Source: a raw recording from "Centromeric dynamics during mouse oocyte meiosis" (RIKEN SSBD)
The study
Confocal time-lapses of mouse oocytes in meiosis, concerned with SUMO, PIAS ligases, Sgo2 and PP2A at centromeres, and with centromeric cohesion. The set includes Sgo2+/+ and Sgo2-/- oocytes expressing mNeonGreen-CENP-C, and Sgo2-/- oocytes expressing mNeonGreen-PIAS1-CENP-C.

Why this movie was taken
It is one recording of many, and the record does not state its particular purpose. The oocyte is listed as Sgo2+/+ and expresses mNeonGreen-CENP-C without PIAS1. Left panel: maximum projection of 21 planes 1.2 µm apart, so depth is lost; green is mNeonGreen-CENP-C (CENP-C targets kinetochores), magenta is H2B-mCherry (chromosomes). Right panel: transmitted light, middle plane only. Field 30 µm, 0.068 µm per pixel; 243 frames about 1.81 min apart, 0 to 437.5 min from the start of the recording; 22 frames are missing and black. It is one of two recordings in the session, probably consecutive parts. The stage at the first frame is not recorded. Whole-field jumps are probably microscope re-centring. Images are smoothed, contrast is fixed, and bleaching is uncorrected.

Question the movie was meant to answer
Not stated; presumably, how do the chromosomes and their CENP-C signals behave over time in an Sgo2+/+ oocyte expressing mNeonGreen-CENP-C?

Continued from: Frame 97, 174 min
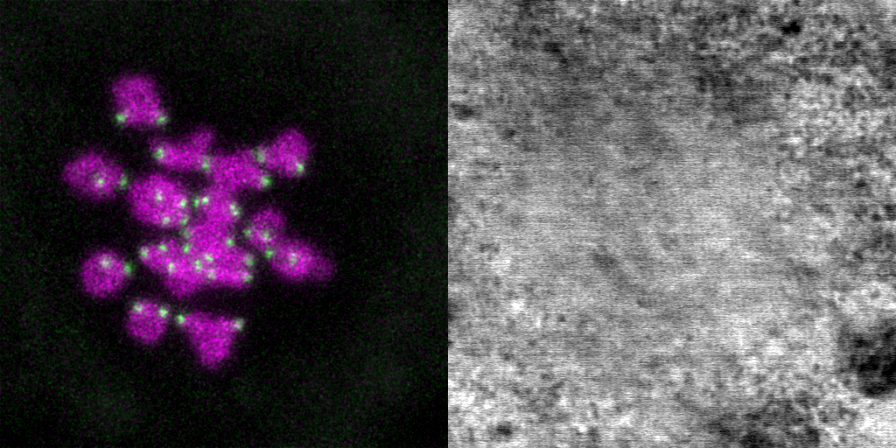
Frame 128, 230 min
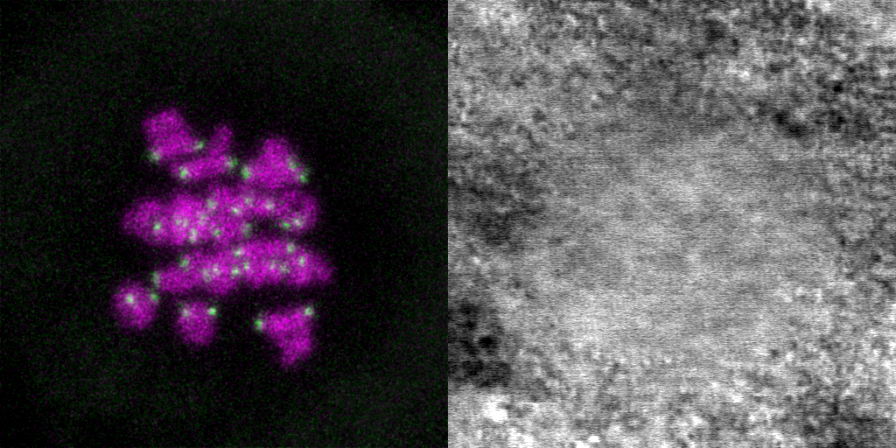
The oocyte still has no anaphase, but its bivalents regroup into tiers. A gap opens in the crowded core, first on one side by about 212 min, and crosses the whole array between 221 and 230 min. It runs nearly parallel to the shared CENP-C axis, and paired foci remain on both sides. Homologues parting would instead open a gap across that axis. Bivalents have probably slid sideways, lining up in projection.

The array shortens along the CENP-C axis by about 3 µm, mostly before 192 min, fitting further spindle tipping toward a side view of the plate. It also shortens across that axis, from about 18.5 to 17 µm, mostly between 192 and 217 min, so tipping is not the whole story; modest compaction is likely. Most resolvable pairs swing together late, consistent with spindle rocking.

The triangular bivalent stretches and relaxes: its corner foci part to about 4.6 µm at 201 to 204 min, fall back to about 2.6 to 3.2 µm by 208 to 222 min, and reach about 3.3 µm at 230 min, with chromatin joined throughout. Such reversible stretch fits opposed microtubule pull on homologues still linked through their arms, supporting meiosis I. The upper rim body slides over its neighbour after about 221 min, so its apparent late widening mixes two chromosomes.

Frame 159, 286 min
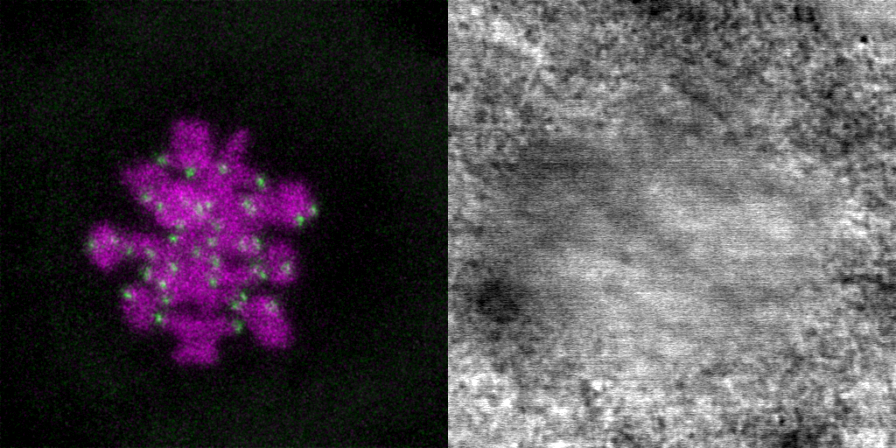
The oocyte still has no anaphase; instead its whole array turns while the bivalents keep sliding. It rotates clockwise by roughly 18 degrees by 248 min and about 30 degrees by 286 min. CENP-C axes and the gap between tiers follow, so the spindle itself probably rotates, although oocyte rolling could contribute.

The tiers are temporary: the gap partly closes by 257 min, reopens along a tilted line at 268 to 277 min, and is nearly filled at 286 min. The leftmost body stands clear of the core until about 257 min and touches it by 262 min. The span along the CENP-C axis rises briefly, then returns to about its 230 min value. Meanwhile the granule-poor zone, which probably marks the unlabelled spindle, becomes clearly oblong, about 25 by 18 µm, with its long axis roughly along the CENP-C pairs and faint streaks across it. This independently supports a spindle now seen largely from the side.

The triangular bivalent stretches: its corner foci hold near 3.3 µm until about 253 min, then reach about 5.2 µm, with continuous chromatin between. Opposed pulling on still-linked homologues would explain this, supporting meiosis I, although crowded neighbouring foci could confuse the pairing.

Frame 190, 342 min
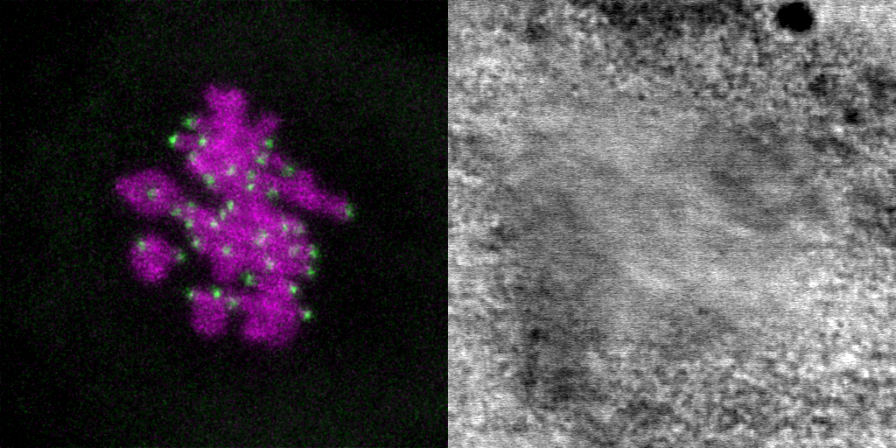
The oocyte still has no anaphase, but it loosens its array at one flank, where whole bivalents stand clear of the core. One is isolated by 295 min, and by 315 to 324 min three line that flank; the middle one stays free, while the upper and lower ones touch the core again at 333 to 342 min. Each carries two CENP-C foci, about 2 to 3 µm apart, mostly on one shared tilted axis. Parting homologues would leave single foci on each side, so these are probably still-linked bivalents displaced towards one pole of a spindle whose granule-poor zone stays oblong, or the near edge of an obliquely viewed plate.

Linked homologues also stretch and recoil. On the opposite flank a rod with a focus at its tip juts out at 304 min, draws back by 324 to 333 min, then extends again to about 5 µm, chromatin continuous. The triangular bivalent, best followed by its outward arms, stretches further: its corner foci reach about 6 µm at 315 to 324 min, one joined to the body only by a thin chromatin strand, then come back to about 5 µm by 342 min, although crowding makes its second focus less certain. Opposed microtubule pull on homologues held by chiasmata explains this, supporting meiosis I. The gaps between tiers again open and partly close, so sliding continues.

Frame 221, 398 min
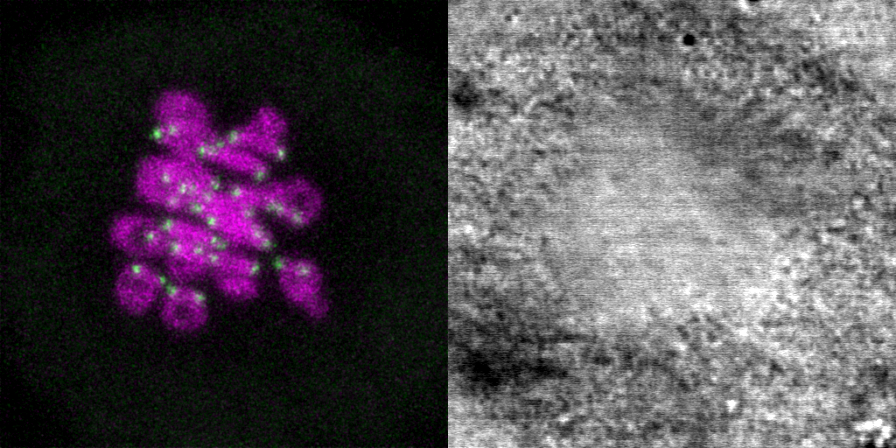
The oocyte still has no anaphase, but it spreads its bivalents out again, and individual shapes become readable. The long rod draws back by 351 min, shoots out again to about 5 µm at 356 min and is absorbed by about 374 min, another reversible stretch of linked homologues. A gap cuts into the core at about 369 min, and by 398 min several gaps run along the shared CENP-C axis, with paired foci on both sides, so bivalents have slid apart sideways rather than split.

Bodies with pale centres appear at the rim, one beside the core by 380 min and at least one more below it by 398 min, each with two CENP-C foci. This fits ring bivalents held by chiasmata on both arms, further support for meiosis I, although folded arms could look similar.

The free left-flank bivalent's foci close from about 3 µm at 360 min to 1.8 µm, while rods near the top stay about 3 to 4 µm long. The granule-poor zone also becomes smaller and rounder from about 374 min, so the spindle probably tips partly back towards an end-on view. Bivalents now also stand clear on the opposite flank, making the rim of an oblique plate likelier than the poleward movement I suggested at 342 min.

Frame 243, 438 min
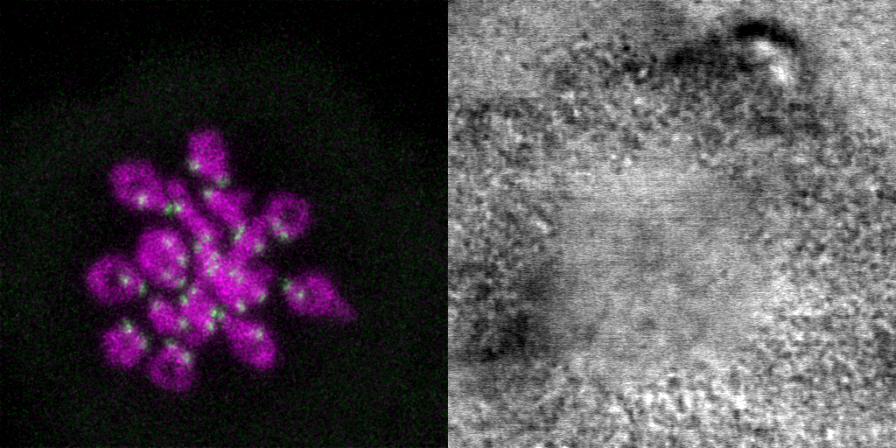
The oocyte ends the recording without anaphase, its bivalents opening from tiers into a rosette with arms outward and most rim centromeres inward. The top crowds at 410 min, then gaps open around the array by 418 min. Three lower rim bivalents, whose CENP-C foci sat about 1.6 to 2 µm apart, narrow together to about 0.9 to 1.5 µm and stay close. Meanwhile the array widens along their axis by about 2.5 µm, and by roughly half as much across it, and the granule-poor zone ends compact and nearly round. Together these support the spindle tipping back towards end-on, with some real loosening of the plate. The whole array also turns anticlockwise by roughly 20 degrees by 425 min, through spindle rotation or oocyte rolling.

Several pale-centred bodies with paired foci persist, best read as ring bivalents still linked in meiosis I. The largest body is still one unit with about four foci, as at the start, so its two probable bivalents have stayed together through all the rearrangement. Because no homologues separate, the movie cannot show Sgo2's protection of centromeric cohesin at anaphase I.

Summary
Meiotic chromosomes stay together because cohesin and chiasmata resist spindle microtubules pulling on their kinetochores. At 0 min the oocyte had no nucleus, and about 20 condensed bodies (19 countable) formed a ring around a nearly empty centre, with most centromeres inward. Their paired CENP-C foci lay about 0.5 to 0.7 µm apart. Some pairs stretched to about 2 µm by 20 min, and inner chromosomes gathered into the centre between about 20 and 67 min. By 76 to 174 min several bodies were rods or triangles with foci about 3 to 4 µm apart and continuous chromatin between them, as expected of bivalents under opposed pull. The crowded core then opened and closed gaps (about 212 to 398 min) as bivalents slid and the array rotated and tilted. Single bivalents stretched and recoiled; the triangular one reached about 6 µm near 315 to 324 min. The array ended as a rosette at 438 min, some rim pairs narrowing again. I saw no anaphase. Meiosis I, prometaphase to metaphase, is strongly favoured.

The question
The movie answers the presumed question partly. Chromosomes and CENP-C foci stayed associated throughout. Pairs separated widely but remained linked by chromatin where resolvable, far beyond the 1.6 ± 0.2 µm reported for sister centromeres at metaphase II [PMC6680117]. The array moved from an open ring (0 and 20 min) through a filling centre (67 min) to a crowded core (174 min) and a rosette (438 min). A three-frame recording with the same position label, probably the later part of this one, shows homologues parting with a close CENP-C doublet leading most resolvable chromosomes. If it is the same oocyte, this was meiosis I and sisters stayed together. Another Sgo2+/+ oocyte of the session entered anaphase I at about 410 to 418 min. Depth collapse mixes tilt with true stretch, and core overlap prevents a full count after about 174 min. This movie alone, without anaphase, cannot show what Sgo2 protects, and one cell cannot establish typical behaviour.

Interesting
First, chromosomes filled an initially open centre (0 to 67 min, crowded by 174 min), and inner pairs widened before rim pairs (about 2 against 1.1 µm at 58 min). This resembles the prometaphase belt of meiosis I, not seen in meiosis II [PMC6680117], and the earlier stretching of inner chromosomes [PMC12457643]. I am fairly sure; tubulin imaging from nuclear envelope breakdown would test it.

Second, CENP-C spacing grew from about 0.6 to 3 to 4 µm. Spindle tipping contributes: the granule-poor zone was oblong along the CENP-C axis at about 273 to 340 min and round at the end. Gradual biorientation and stretching of bivalents could contribute as much. I am sure of the projected widening, not of each share. Measuring 3D distances in the original stacks, with brief microtubule depolymerization, would separate them.

Third, the largest body carried four foci and more than twice the typical H2B signal early on, and it was still one unit at 438 min. Two bivalents may be physically joined; I am moderately sure they are two, unsure of the link. Chromosome-specific labelling would test it.

Fourth, from about 340 min what looks like the oocyte edge enters the field, within several micrometres of the chromosomes at 438 min, but not at 0 or 20 min. The spindle may have migrated towards the cortex. My confidence is low, because re-centring and rolling interfere; whole-oocyte imaging with a membrane marker and actin inhibition would test it.

